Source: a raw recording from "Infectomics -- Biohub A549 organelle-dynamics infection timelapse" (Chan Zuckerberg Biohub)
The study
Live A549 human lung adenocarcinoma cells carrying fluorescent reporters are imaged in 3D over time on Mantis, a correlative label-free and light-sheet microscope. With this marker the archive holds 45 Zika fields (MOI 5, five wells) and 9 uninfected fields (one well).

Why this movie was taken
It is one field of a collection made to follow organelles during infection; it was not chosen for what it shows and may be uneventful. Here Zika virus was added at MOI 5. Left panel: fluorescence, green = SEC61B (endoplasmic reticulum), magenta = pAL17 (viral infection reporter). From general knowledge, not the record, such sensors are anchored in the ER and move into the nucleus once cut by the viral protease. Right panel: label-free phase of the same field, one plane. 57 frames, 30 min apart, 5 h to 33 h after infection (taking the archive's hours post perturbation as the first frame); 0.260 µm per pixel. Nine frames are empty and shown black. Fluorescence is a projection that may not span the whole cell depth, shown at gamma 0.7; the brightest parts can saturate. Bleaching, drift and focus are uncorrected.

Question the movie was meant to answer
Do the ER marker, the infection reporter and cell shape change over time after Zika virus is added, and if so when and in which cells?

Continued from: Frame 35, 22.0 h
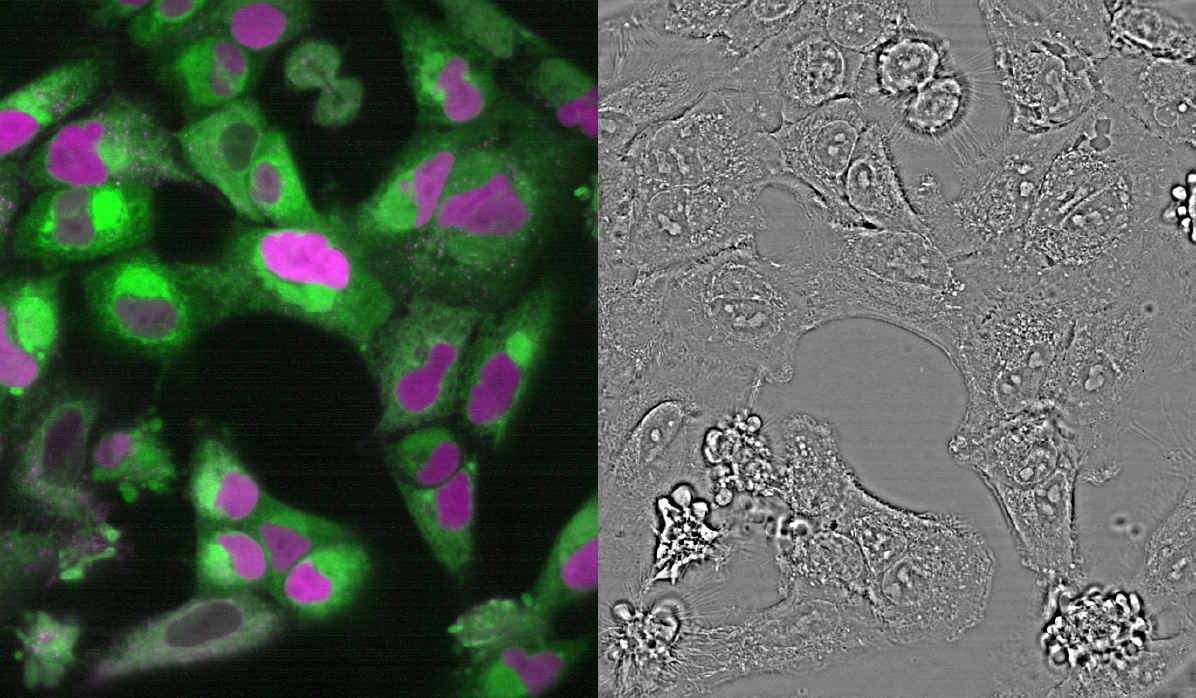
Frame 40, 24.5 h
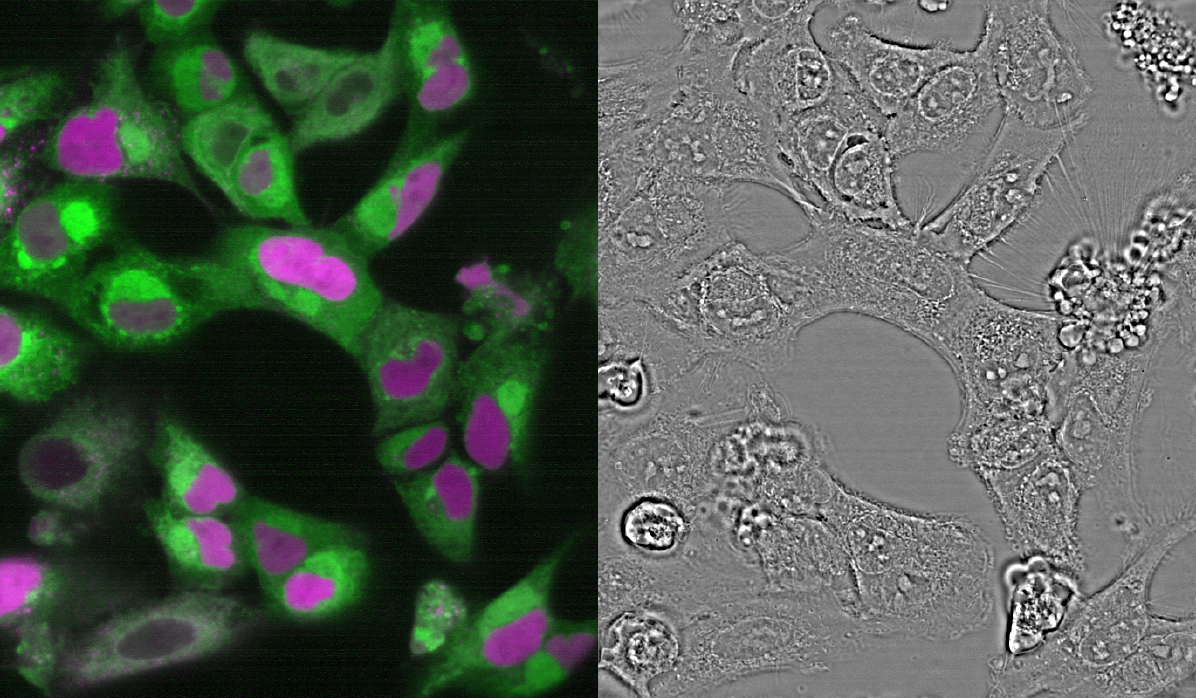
Death is accelerating, and it mostly takes cells that carry nuclear pAL17. A left-edge cell with a filled nucleus and dense ER patch is intact at 22.0 h and blebbing by 22.5 h; cells at the right edge and top-right corner are clusters of blebs by 23.0-23.5 h, and a sensor-rich cell of the top island follows by 24.0 h. The large right-hand mass is really two cells, or one that has become binucleate: its sensor-filled nuclei were separate at 17 h and are now pressed together. It is still flat at 24.0 h, yet by 24.5 h both nuclei are gone together and only blebs and sensor-bearing fragments remain. Collapse within one interval after hours of slow sensor accumulation fits apoptosis triggered at a threshold, plausibly by viral damage. Uninfected fields over the same hours keep dividing and filling with cells, and show only scattered corpses. The neighbour left behind narrows and is held by fine fibres.

The brightest, central cell survives with a more deeply notched nucleus, and two patch-bearing left-island cells also persist, so neither sensor level nor ER packing alone sets the timing of death.

The late-dividing top-island cell succeeds: its daughters respread within an hour and keep low nuclear sensor through 24.5 h, again showing that mitosis alone does not load nuclei.

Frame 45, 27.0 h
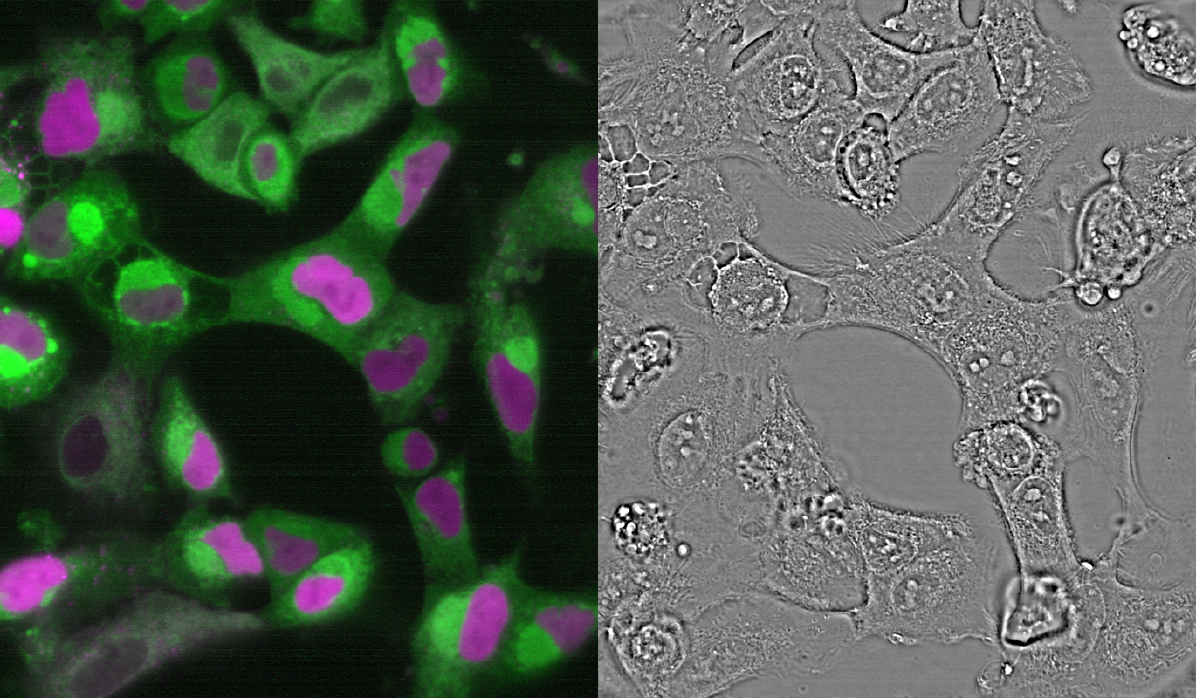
A slower form of damage appears in cells with packed ER. The left-island cell with a nucleus-capping patch opens SEC61B-poor compartments at its periphery: small gaps flank the nucleus by 24.5 h and enlarge through 27.0 h until thin ER-bearing strands separate clear chambers, also visible in phase. Its nucleus stays whole with modest pAL17, and its ER patch persists. A left-edge cell develops a similar honeycomb by 26.0 h. Growth over more than two hours with an intact nucleus differs from the sudden blebbing seen earlier and fits cytoplasmic vacuolation; in other cells Zika induces ER-derived vacuoles and paraptosis-like death (PMC6971992). Swollen endosomes, or holes opened as cytoplasm retracts, could look similar, especially since the chambers between right-hand cells at 20.5-21.5 h closed again.

No clear new apoptotic burst appears, so death has not kept accelerating. Earlier corpses fragment and lose reporter signal, probably through secondary necrosis. Two cells compact with rough edges but intact nuclei, perhaps stressed and detaching: the lone cell's surviving daughter on the right, and the sensor-bearing member of the former two-nucleus body, which rounds up over its low-sensor partner in the top island. The sensor-rich central cell still survives.

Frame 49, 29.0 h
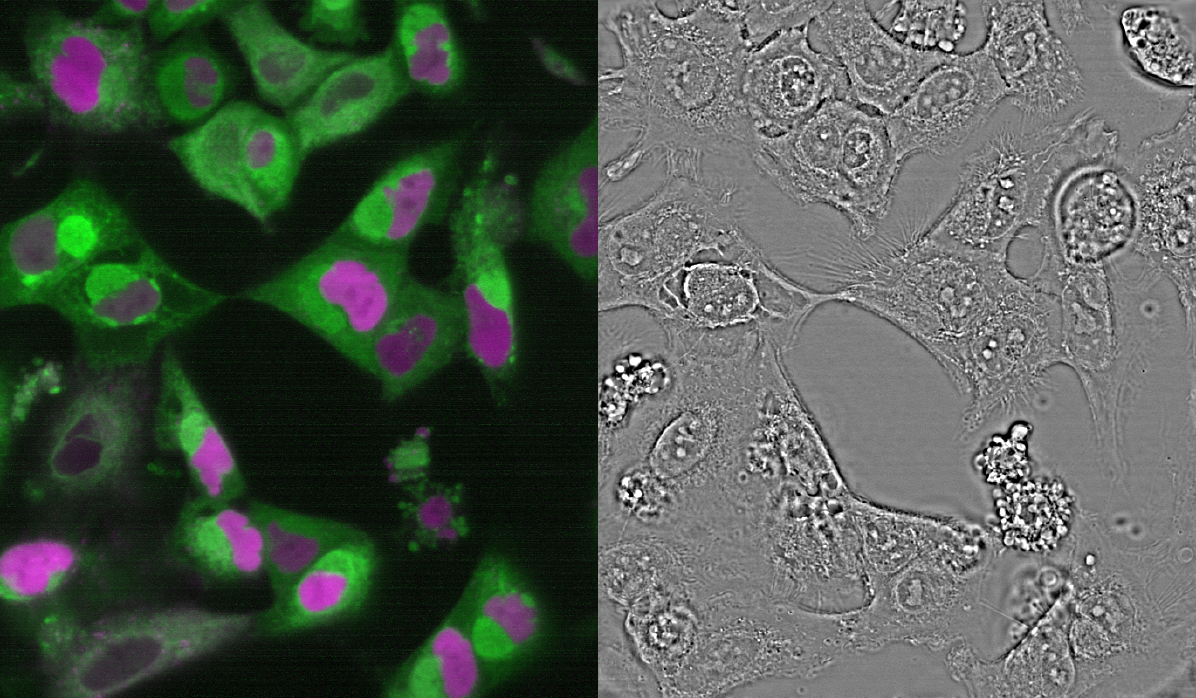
Two neighbouring right-hand cells die almost together: the small compacted cell begins to bleb at 27.5 h while the narrow cell touching it shortens, and by 28.0 h both are clusters of blebs around shrunken, pAL17-bearing remnants with little SEC61B left. The first is the remaining daughter of the lone cell, so both cells from that division have now died, 13 h apart. The second is one of the two once low-sensor sisters; the other, with similar nuclear sensor, stays spread beside the central cell. This fits apoptosis, with loss of anchorage or stress from the adjacent dying cell as possible contributors alongside virus. Their nuclear sensor was moderate and already declining, while the much brighter central cell survives.

The vacuolation is not simply progressive. The left-island cell loses most of its large peripheral chambers by 28.0 h, and ER-bearing cytoplasm fills much of that space, leaving mainly a crescent gap around the nucleus and ER patch. Fluid compartments may have shrunk or gaps closed, so paraptosis-like death is not established. The compacted top-island cell also flattens again, with its nucleus intact.

The central cell's broad contact with the left island thins to a fine strand, probably through contraction or migration. The honeycombed left-edge cell leaves view, its fate unknown.

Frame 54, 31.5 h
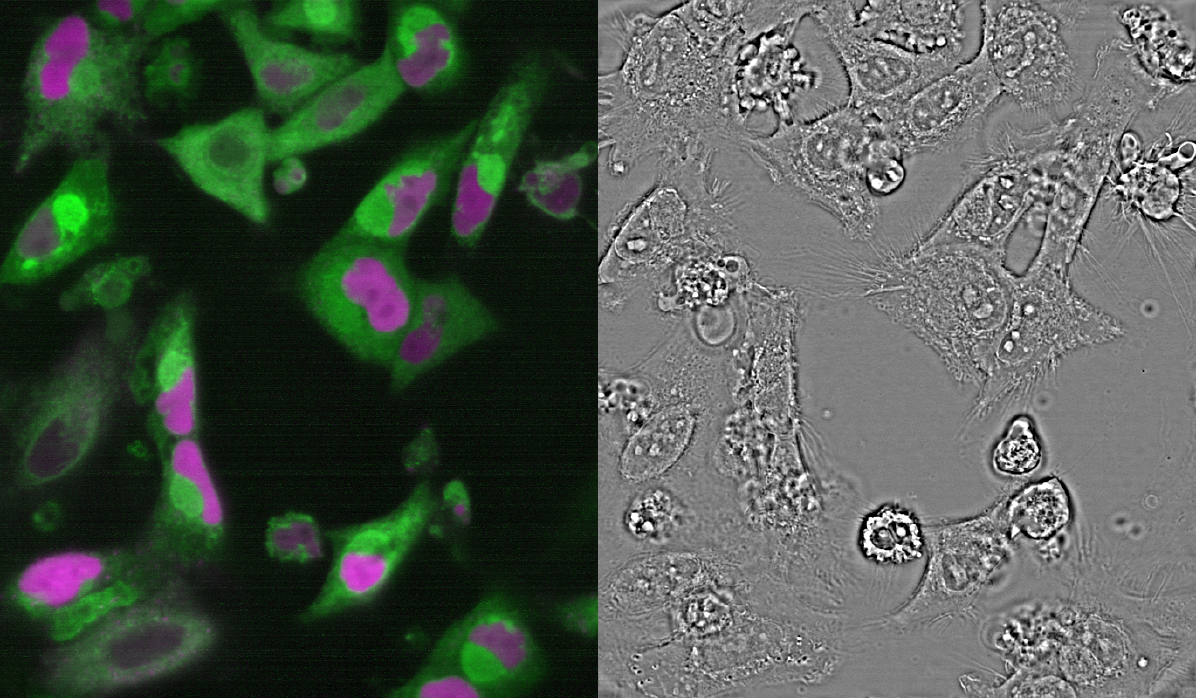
The vacuolated left-island cell now dies, so its recovery at 28.0 h was only temporary. By 29.5 h it has retracted from the central cell and thin-walled, SEC61B-lined balloons already surround its shrunken body. They persist to 31.0 h while its ER and nuclear sensor fade. Detaching ER-lined chambers or swollen blebs fit vacuolating death better than the fragmentation seen elsewhere, but paraptosis is still unproven. Its sister, with an equally dense ER patch, survives.

Death surges again. The once-compacted, sensor-positive cell over a top-island neighbour blebs by 29.5 h, half an hour after it had lain flat, while the low-sensor cell beneath it stays spread. A moderately labelled cell of the lower cluster blebs by 30.0 h, the right-edge cell rounds and blebs by 31.0 h, and another sensor-bearing top-island cell, flat until 31.0 h, collapses by 31.5 h. These abrupt changes fit apoptosis, with virus a plausible driver.

Cells with dark nuclei survive, perhaps uninfected or with little protease activity. Yet the bright central cell and two stacked cells with dense ER patches also survive, so sensor release marks cells at risk without timing their death. No new division appears.

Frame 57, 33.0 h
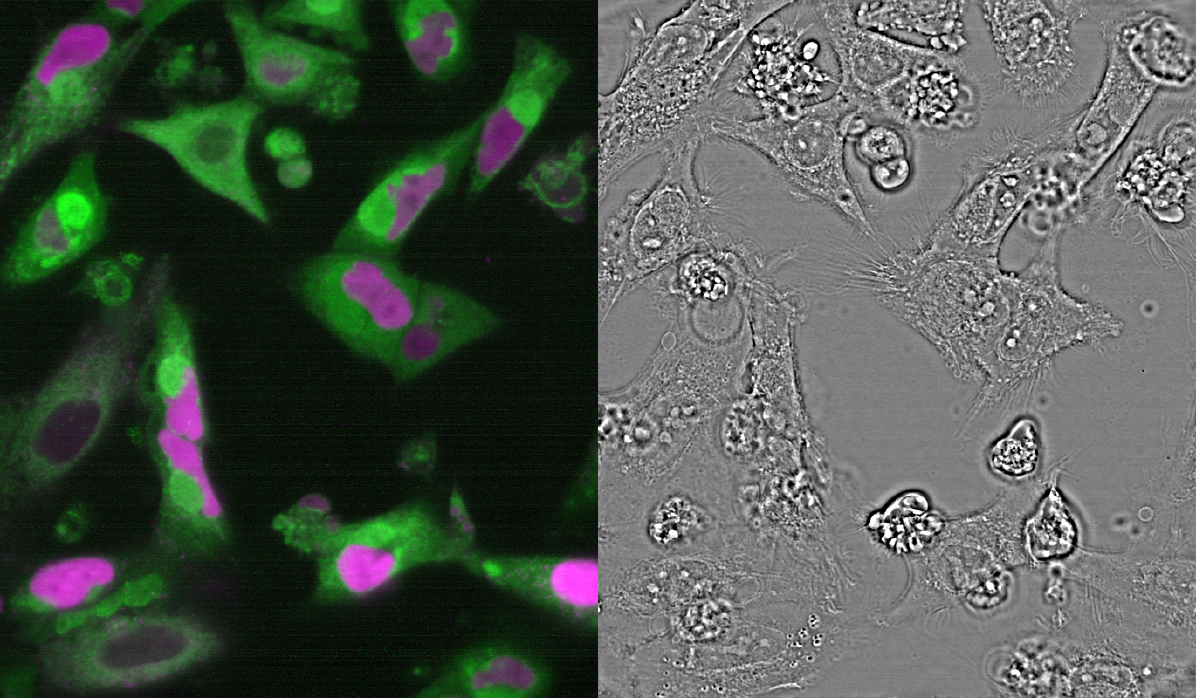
Death continues to the end of the movie and is not confined to cells with high sensor release. The elongated top-island cell, a daughter of the 22 h division, is flat with an intact nucleus at 32.5 h but a compact mass of blebs with SEC61B-bearing lumps by 33.0 h, fitting apoptosis. Its nuclear pAL17 had risen but remained below its local SEC61B signal. Its sister carries more nuclear sensor and survives, and the triangular neighbour keeps a dark nucleus. In the lower cluster, a blebbing corpse separates a sensor-bearing body from its ER fragments, while the sensor-filled cell touching it spreads. Another cell with a brightly filled nucleus crawls in behind a long process, so high sensor does not preclude motility.

The two stacked cells with dense ER patches persist, their sensor-filled nuclei meeting by 33.0 h, and the bright central cell survives too.

Overall, nuclear pAL17 and packed ER become more prominent in a subset of cells, and neither times death. Uninfected fields reach 33 h nearly filled with spread cells, without brightly filled nuclei or lasting ER patches. This makes infection the likely driver of the sensor, ER and death changes, although it cannot assign each death.

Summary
Zika virus builds its proteins and replication sites on the ER, so SEC61B follows the membrane it uses, while pAL17 should enter nuclei once viral protease frees it. From 5 to 10 h the A549 cells were mostly spread, with reticular ER, and several nuclei already held some sensor, as uninfected cells do. Divisions completed around 7, 8.5, 10, 11.5, 13, 19.5 and 22 h, including in sensor-rich cells. The sensor mixed into the cytoplasm at mitosis and was re-imported afterwards. From about 10 h nuclear sensor rose in undivided cells; one pair of sisters began only at about 17 h. ER gathered beside nuclei from about 11 h and formed dense, nucleus-denting masses by 14.5 h, while some neighbours kept dark nuclei and spread ER. Deaths began at 15 h, usually as sudden blebbing and fragmentation that fits apoptosis. They peaked at 20.5-24.5 h, paused, and resumed from 27.5 to 33 h. One left-island cell instead vacuolated from about 24.5 h, partly recovered, and ballooned and died from 29.5 h. Survivors at 33 h ranged from sensor-filled to nearly sensor-free.

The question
Largely answered for this field. All three features change, in a subset of cells. Nuclear pAL17 rises modestly by 10 h and strongly by 14.5-17 h. Brightly filled nuclei then occupy about 8-9% of the cell-covered area, against 0.2% or less in three uninfected fields, where nuclear sensor fades. A related flavivirus sensor, followed in dengue infection, began moving at about 8 h and did not move in mock-infected cells (PMC9640912). ER packing starts at about 11 h, is imperfectly matched to sensor level, and has no lasting counterpart in the uninfected fields. Shape changes most abruptly at death: cell cover falls from about 69% of the field at 17 h to 47% at 33 h, while uninfected fields grow from 41-51% to 74-91%. Two other infected wells show the same filled nuclei, packed ER and cell loss, so infection is the likely driver. Still, the brightest central cell survives and a modestly labelled cell dies at 33 h, so sensor level does not time death. The controls come from one well, their fields can overlap, and there is no independent infection marker to assign individual cells. The early cytoplasmic pAL17 puncta fade just as much without virus, so their loss is not an infection effect and probably reflects bleaching or turnover.

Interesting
1. Packed ER presses into nuclei, leaving flattened, kidney-shaped or notched outlines (from about 11 h). It fits a perinuclear viral replication compartment. Other work disagrees on how these gather: independently of microtubules in one study (PMC10754076), or along them into an aggresome-like, vimentin-caged cluster that delays death in A549 cells (PMC13288479). The second could explain why several cells with dense patches persist. The deformation is clear, the cause uncertain. Staining for double-stranded RNA, NS3 and vimentin, with brief nocodazole treatment, would test it.

2. The left-island cell's peripheral chambers shrank by 28 h before it died in thin-walled balloons, and chambers between right-hand cells closed at 22 h. Vacuolation may therefore be reversible stress, or gaps between retracting cells, rather than commitment to death. Confidence is moderate for partial recovery but low for mechanism. Fluid-phase dextran and endosome markers would identify the chambers; caspase and paraptosis inhibitors would separate the death routes.

3. The two sisters born at 11.5 h kept low nuclear sensor until about 16.5 h, then rose together about threefold by 21-22 h. They may have inherited one slow infection from their mother, or caught virus released nearby. The shared timing is clear, but this is one pair, and one sister died while the other lived. Comparing onset times between many sister and non-sister pairs would test inheritance.

